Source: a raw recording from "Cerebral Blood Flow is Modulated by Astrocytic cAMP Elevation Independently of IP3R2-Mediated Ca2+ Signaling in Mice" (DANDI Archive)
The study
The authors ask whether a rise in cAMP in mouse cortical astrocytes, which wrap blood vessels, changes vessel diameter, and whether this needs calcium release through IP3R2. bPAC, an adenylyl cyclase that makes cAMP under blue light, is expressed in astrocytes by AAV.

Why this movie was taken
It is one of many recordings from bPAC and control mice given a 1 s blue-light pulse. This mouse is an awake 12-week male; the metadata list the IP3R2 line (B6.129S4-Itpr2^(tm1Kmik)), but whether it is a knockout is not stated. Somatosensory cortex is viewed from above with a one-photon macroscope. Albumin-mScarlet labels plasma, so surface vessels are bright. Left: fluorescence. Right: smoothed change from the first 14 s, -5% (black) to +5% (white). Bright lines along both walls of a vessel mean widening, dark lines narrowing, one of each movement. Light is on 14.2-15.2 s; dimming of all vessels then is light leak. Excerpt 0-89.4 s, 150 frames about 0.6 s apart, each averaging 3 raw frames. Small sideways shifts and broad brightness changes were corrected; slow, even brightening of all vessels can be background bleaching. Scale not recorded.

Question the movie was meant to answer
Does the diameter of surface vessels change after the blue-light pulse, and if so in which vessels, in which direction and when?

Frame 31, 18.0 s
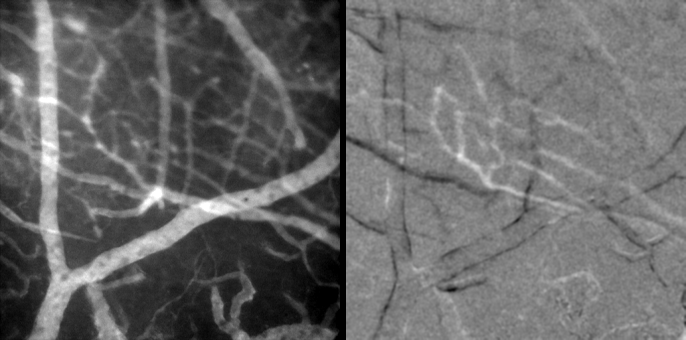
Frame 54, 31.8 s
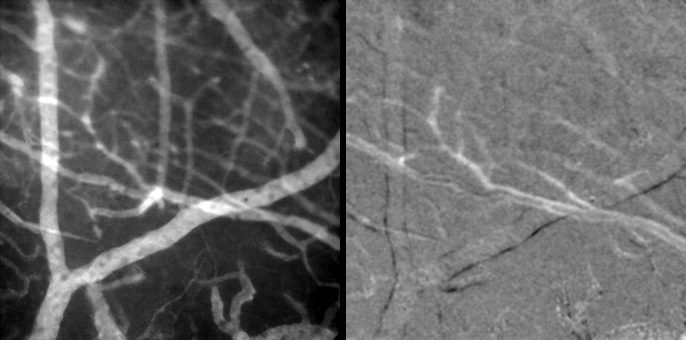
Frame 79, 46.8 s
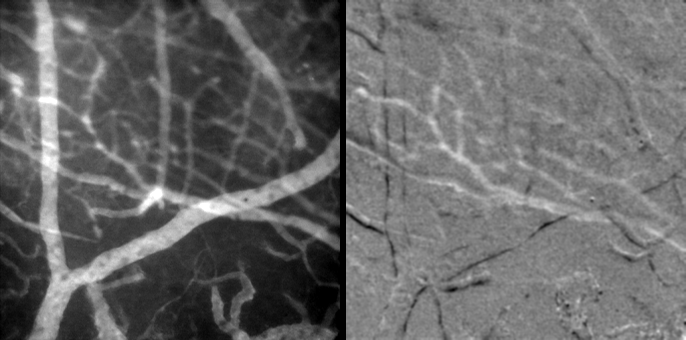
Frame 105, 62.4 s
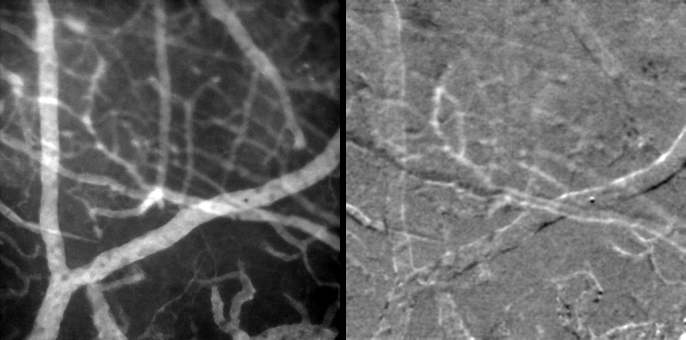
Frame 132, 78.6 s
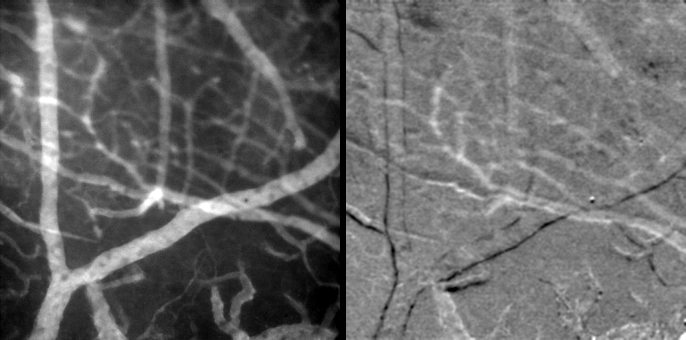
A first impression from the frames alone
Converging venous feeders alternate plasma-rich and darker blood about every 3 s, perhaps faster after 62 s. Seen: the kymograph across the crossing vein shows regular bright beads on the diagonal's side from about 18 s to the end, while the other side changes more slowly. The diagonal and upstream limb brighten at different times (diagonal bright and limb dark at 18.0 s; limb and crossing vein bright at 35.4 s; diagonal dark at 33.0 and 51.0 s). By eye, bead spacing is about 3.1 s at 18-56 s and about 2.7 s after 62 s. Known: red cells are unlabelled and absorb light, so lumen brightness depends on the local plasma fraction. Inference: red-cell partitioning upstream may switch rhythmically, or arteriolar vasomotion may change the two drainage territories out of phase. A respiratory pressure oscillation aliased by 0.6 s sampling remains possible. The background does not mention such a rhythm.

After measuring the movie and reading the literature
Three-second plasma waves travel along a brain vein
In one awake mouse, a small cortical vein showed waves of brighter blood, probably richer in plasma, about every 3 seconds in both movies examined, moving along the vein; in one movie a second feeding vein showed them about a third of a cycle later.

The tests that could settle cause come first, because they cannot be run here: there is no respiration record, no red-cell label and no raw 5 Hz frames. What follows is one vein in one mouse, seen in two movies, plus a weaker rhythm in one control mouse.

Plasma is labelled and red cells are dark, so lumen brightness should follow the plasma share of the blood. The rhythm the first reader noticed is real. The diagonal feeder, the limb and the crossing vein oscillate near 0.33 Hz, well above the background, inside the lumen rather than at the walls. Image shifts of 0.02-0.03 px are too small to cause it. Three of six movies show such a rhythm.

The wave moves along the vein. Lag grows steadily at about 400 px/s in the main movie and similarly in 355. The scale is unknown, so this is not a blood speed. Averaging three 0.2 s frames could have folded a breath or heartbeat into this band. I simulated that sampling: a true 0.33 Hz carried wave gives a phase intercept near -11 degrees, aliased rates give 60 to 154 degrees in size. The 14 measured points lie between -28 and +4. Delays are not perfectly equal: slow fluctuations lag somewhat longer at the far points.

The two feeders are out of step by about a third of a cycle, far beyond chance coherence. 'Alternate' is therefore loose. This rests on one pair in one movie. A nearly constant phase describes it better than a late arrival or an exact swap of red cells, and I have no mechanism for it.

Evidence for two unmixed streams is weaker. Regression favours the diagonal on one side and the limb toward the other just past the junction, but the limb clearly leads at one position only, little of it remains downstream, and the phase drifts later at both edges.

Background tissue is in near-antiphase, perhaps from the brightness correction, but is too small to make the vein signal.

The rhythm precedes the light and a weaker one occurs in a control, so it is not evidence for cAMP. The speeding-up after 62 s is not established, and the other two rhythmic movies slow late.

The source paper could not be read. The nearest paper opened reports 0.15-0.50 Hz flow oscillation in rat pial venules, attributed mainly to respiration; network models predict haematocrit oscillation. What may be new is seeing such waves travel in an awake cortical vein. Their origin is unresolved.

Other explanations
1. Aliased breathing or heartbeat: about 0.05. For: 5 Hz raw rate, 3-frame averaging, no respiration record. Against: simulating this sampling with a 0.36 s carried delay, a true 0.33 Hz rhythm gives a phase intercept near -11 deg, whereas seven true rates from 1.33 to 10.33 Hz give 60 to 154 deg in size and keep only 3-24% of their amplitude. Measured: -28 to +4 deg. A true slow respiratory or behavioural modulation is not excluded.
2. Movement or focus as main cause: about 0.03. For: image shifts correlate in band, r up to 0.67. Against: shifts are 0.02-0.03 px and the signal fills the lumen.
3. Diameter pulsation: about 0.07. Against: no paired wall lines. My width measure was contaminated by brightness and cannot test it.
4. Processing: about 0.03 as source. For: background is in near-antiphase (about 145 deg, coherence 0.76), as dividing out broad brightness could produce. Against: the background's whole fluctuation is 0.22%, against about 1% in-band in the limb, and the limb's phase is about -100 deg, not 180.
5. Feeder offset as one signal with different transit times: about 0.25. Against: phase stays at -88 to -132 deg from 0.15 to 0.69 Hz; fit 0.83, against 0.99 for a free constant phase (the latter has one more parameter).
6. Exact swapping of red cells between feeders: about 0.15. Inverted copy leading by 0.5 s: fit 0.93, better than 5 with equal parameters.

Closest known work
Nearest opened: PMC5622169 (passages), laser speckle of rat pial vessels. Same: a 0.15-0.50 Hz component, strongest in venules, attributed mainly to respiration. Different: flow rather than plasma fraction, 1 Hz sampling; the passages read give no travel along a vein or phase between feeders.
PMC9270315 (opened in part): model of self-sustained flow and haematocrit oscillation in a three-node network, citing Kiani 1994 (model) and Kimura 1996 (tumour, in vivo), neither opened. Same: haematocrit waves carried by flow. Different: theory.
PMC7571285, PMC5114676 (abstracts only): red-cell partitioning in artificial networks.
Left as possibly new: travelling plasma/red-cell waves seen in a cortical vein of an awake mouse, and one pair of feeders a third of a cycle apart. Unmixed venular streams are established knowledge; one search for a cortical example found nothing relevant.

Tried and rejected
Half-maximum width: rejected, followed lumen brightness and failed on the limb. Rate change after 62 s: not established. Fixed delay and exact antiphase between feeders: neither fits fully.
Against my reading: delays are somewhat longer at 0.10-0.26 Hz (0.5-0.7 s) than above (0.4-0.5 s) at the far points, and at (240,212) a constant phase fits slightly better than a delay (10 v 11 deg); stream mixing may explain this. A point near mid-lumen far downstream did not fit one delay. Phase across the vein just past the junction drifts later at BOTH edges (-37 and -36 deg at 6 px either side), which slower flow or weak signal at the edges would also give, so the phase map does not by itself show two streams. Travel in 372 was inconsistent across rows. Vessels tried as arterioles gave only 0.2-0.4%.

